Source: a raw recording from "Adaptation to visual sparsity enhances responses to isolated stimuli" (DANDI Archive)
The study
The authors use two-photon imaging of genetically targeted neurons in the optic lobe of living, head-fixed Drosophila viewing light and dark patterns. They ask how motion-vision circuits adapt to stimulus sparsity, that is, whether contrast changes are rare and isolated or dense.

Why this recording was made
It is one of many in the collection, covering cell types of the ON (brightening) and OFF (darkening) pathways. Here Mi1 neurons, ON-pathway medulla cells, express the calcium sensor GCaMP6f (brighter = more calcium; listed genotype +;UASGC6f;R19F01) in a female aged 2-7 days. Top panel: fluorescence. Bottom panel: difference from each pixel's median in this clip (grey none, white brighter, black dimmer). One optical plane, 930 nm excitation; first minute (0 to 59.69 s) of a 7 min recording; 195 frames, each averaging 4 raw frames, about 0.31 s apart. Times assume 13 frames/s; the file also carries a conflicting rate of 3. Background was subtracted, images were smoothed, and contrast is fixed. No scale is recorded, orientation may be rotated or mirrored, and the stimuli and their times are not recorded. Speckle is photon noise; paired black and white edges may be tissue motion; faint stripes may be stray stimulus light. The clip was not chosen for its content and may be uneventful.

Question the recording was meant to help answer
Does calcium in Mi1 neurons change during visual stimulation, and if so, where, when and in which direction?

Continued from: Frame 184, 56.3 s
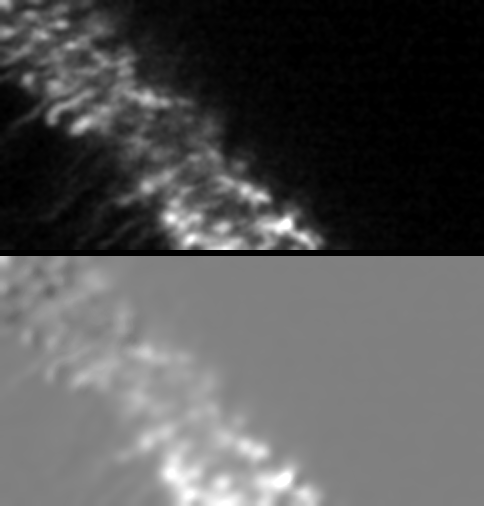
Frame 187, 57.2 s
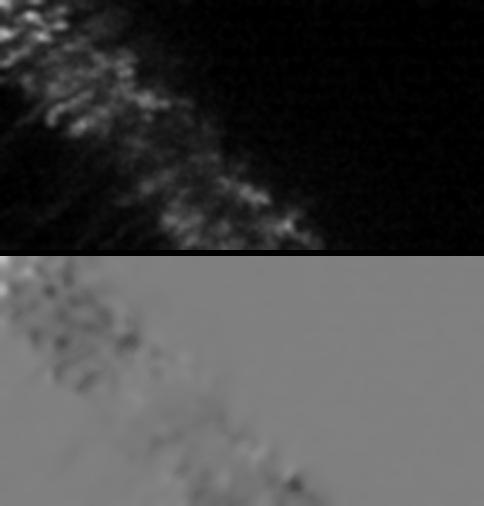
Calcium drains from the Mi1 arbors in the order they had filled, ending the pass that began at 55.7 s. The central and tapering arbors lose most of their surge within one frame step, by 56.6 s, then decline more slowly to about median by 56.9 s and slightly below it in places by 57.2 s. The first drop is about as fast as GCaMP6f can report, so excitatory drive probably ended near the 56.3 s peak, with renewed inhibition after darkening a likely cause.

Much of the dense end, around the ring, is already below median at 56.6 s. The in-between columns and border arbors keep a weak excess through 56.9 s, perhaps from lingering input. By 57.2 s most of the band is below median; only the extreme dense-end corner stays slightly above, a remnant of its earlier rise rather than new activity.

Paired edges at the loops and tip indicate movement, making their fine differences unreliable, but the tapering arbors keep their layout as they dim, favouring falling calcium.

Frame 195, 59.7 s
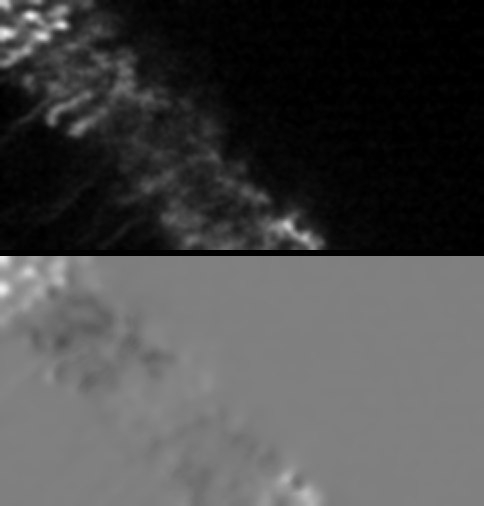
The Mi1 population ends the minute with calcium raised at the two opposite ends of the band and low between them. A compact patch beside the tip rises at 57.5–57.8 s with smaller central gains, then fades by 58.2 s as the tip dips below median. The outermost dense-end arbors meanwhile rise and stay high through 59.7 s, briefly joined by part of the ring at 58.5 s. The tip climbs from 58.5 s, peaks near 58.8 s with modest central help, and keeps a smaller excess after the central arbors drain. Ring, loops and border sink together from 58.8 s.

Simultaneous activity at both ends fits separate bright features better than one moving edge. Sustained excess probably reflects lasting release from inhibition there. Striped edges at 58.8 s suggest movement, but the broad regional differences persist.

Across the minute, Mi1 calcium rose and fell column group by column group. The brief crossings recur about every six seconds in alternating directions and fall at the same seconds in two other flies of this collection, so they very probably follow the visual stimulus schedule. Slower activity between them, like that seen here, is not shared between the flies, and its link to vision remains inference.

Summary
Mi1 neurons carry the ON signal column by column. From other work, brightening lifts L1's glutamatergic inhibition, so Mi1 depolarizes, calcium enters and T4 cells are excited; GABAergic circuits also contribute to Mi1's ON selectivity (PMC6845231). Here GCaMP6f reported two kinds of activity. First, brief pulses recruited most of the band. Those at 0.3 and 4.3 s rose in almost all columns at once. From 7.4 s, nine more came at about 7.4, 13.1, 19.9, 25.5, 31.9, 37.5, 44.2, 49.8 and 56.1 s, each crossing the band in roughly 0.3–0.9 s. Their direction alternated every time: dense end to tip at 7.4, 19.9, 31.9, 44.2 and 56.1 s, tip to dense end at the others, giving a full cycle of about 12.3 s. Second, slower and more local changes filled the gaps: a long elevation from 8 to 18 s, lows at 3.4, 21.5 and 46.2 s, and finer patches such as those at 26.8–29.2 s. At 59.7 s the outermost dense-end arbors and tip were raised while the ring and loops between them were low. Release and return of inhibition is a likely cause, but neither L1 nor the stimulus was observed.

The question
The movie, read with its sister recordings, largely answers it. Mi1 calcium clearly changes in both directions relative to the clip median, in arbors and some neurites. Rises stand out at 0.3, 4.3, 7.4, 13.2, 31.7–32.0, 37.2–37.8 and 56.0–56.3 s, falls at 3.4, 13.8, 21.5, 38.5 and 57.2 s. The pulses occur at the same seconds in the first minute of two other flies expressing GCaMP6f in Mi1, so they follow a common experimental schedule, very probably the visual stimulus; at 0.3 s the onset of scanning is an alternative. Opposite regional states, seen in registered arbors, favour calcium over a global gain change or movement. What the movie cannot show is which stimulus was given, whether each rise was a response to brightening, or the effect of sparsity. Below median need not mean below rest.

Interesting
1. Activation crossed the band in strictly alternating directions, nine times, about six seconds apart. A bright feature sweeping back and forth could do this, as could flashes in that order; spontaneous waves are unlikely because other flies pulse at the same times. Confidence: high for order and timing, moderate for a moving stimulus. Test: align to the stimulus log, map receptive fields, and compare moving edges with shuffled flashes and darkness.

2. Inner-edge loops and border arbors, on opposite sides of the band, dominated together at 42.5 s, but the border rose without the loops at 48.9 and 52.0 s. They may be adjacent columns with partly shared input. Confidence: low, since between pulses they are only moderately correlated and every group joins the big crossings. Test: sparse single-cell labelling, with correlations after motion correction.

3. Activity between the pulses differed from fly to fly while the pulses agreed. Each imaged patch may view a different part of the pattern, or this activity may be ongoing and unrelated to vision. Confidence: high that it differs, low for the cause. Test: repeat the identical stimulus in one fly and ask whether the slow activity repeats.

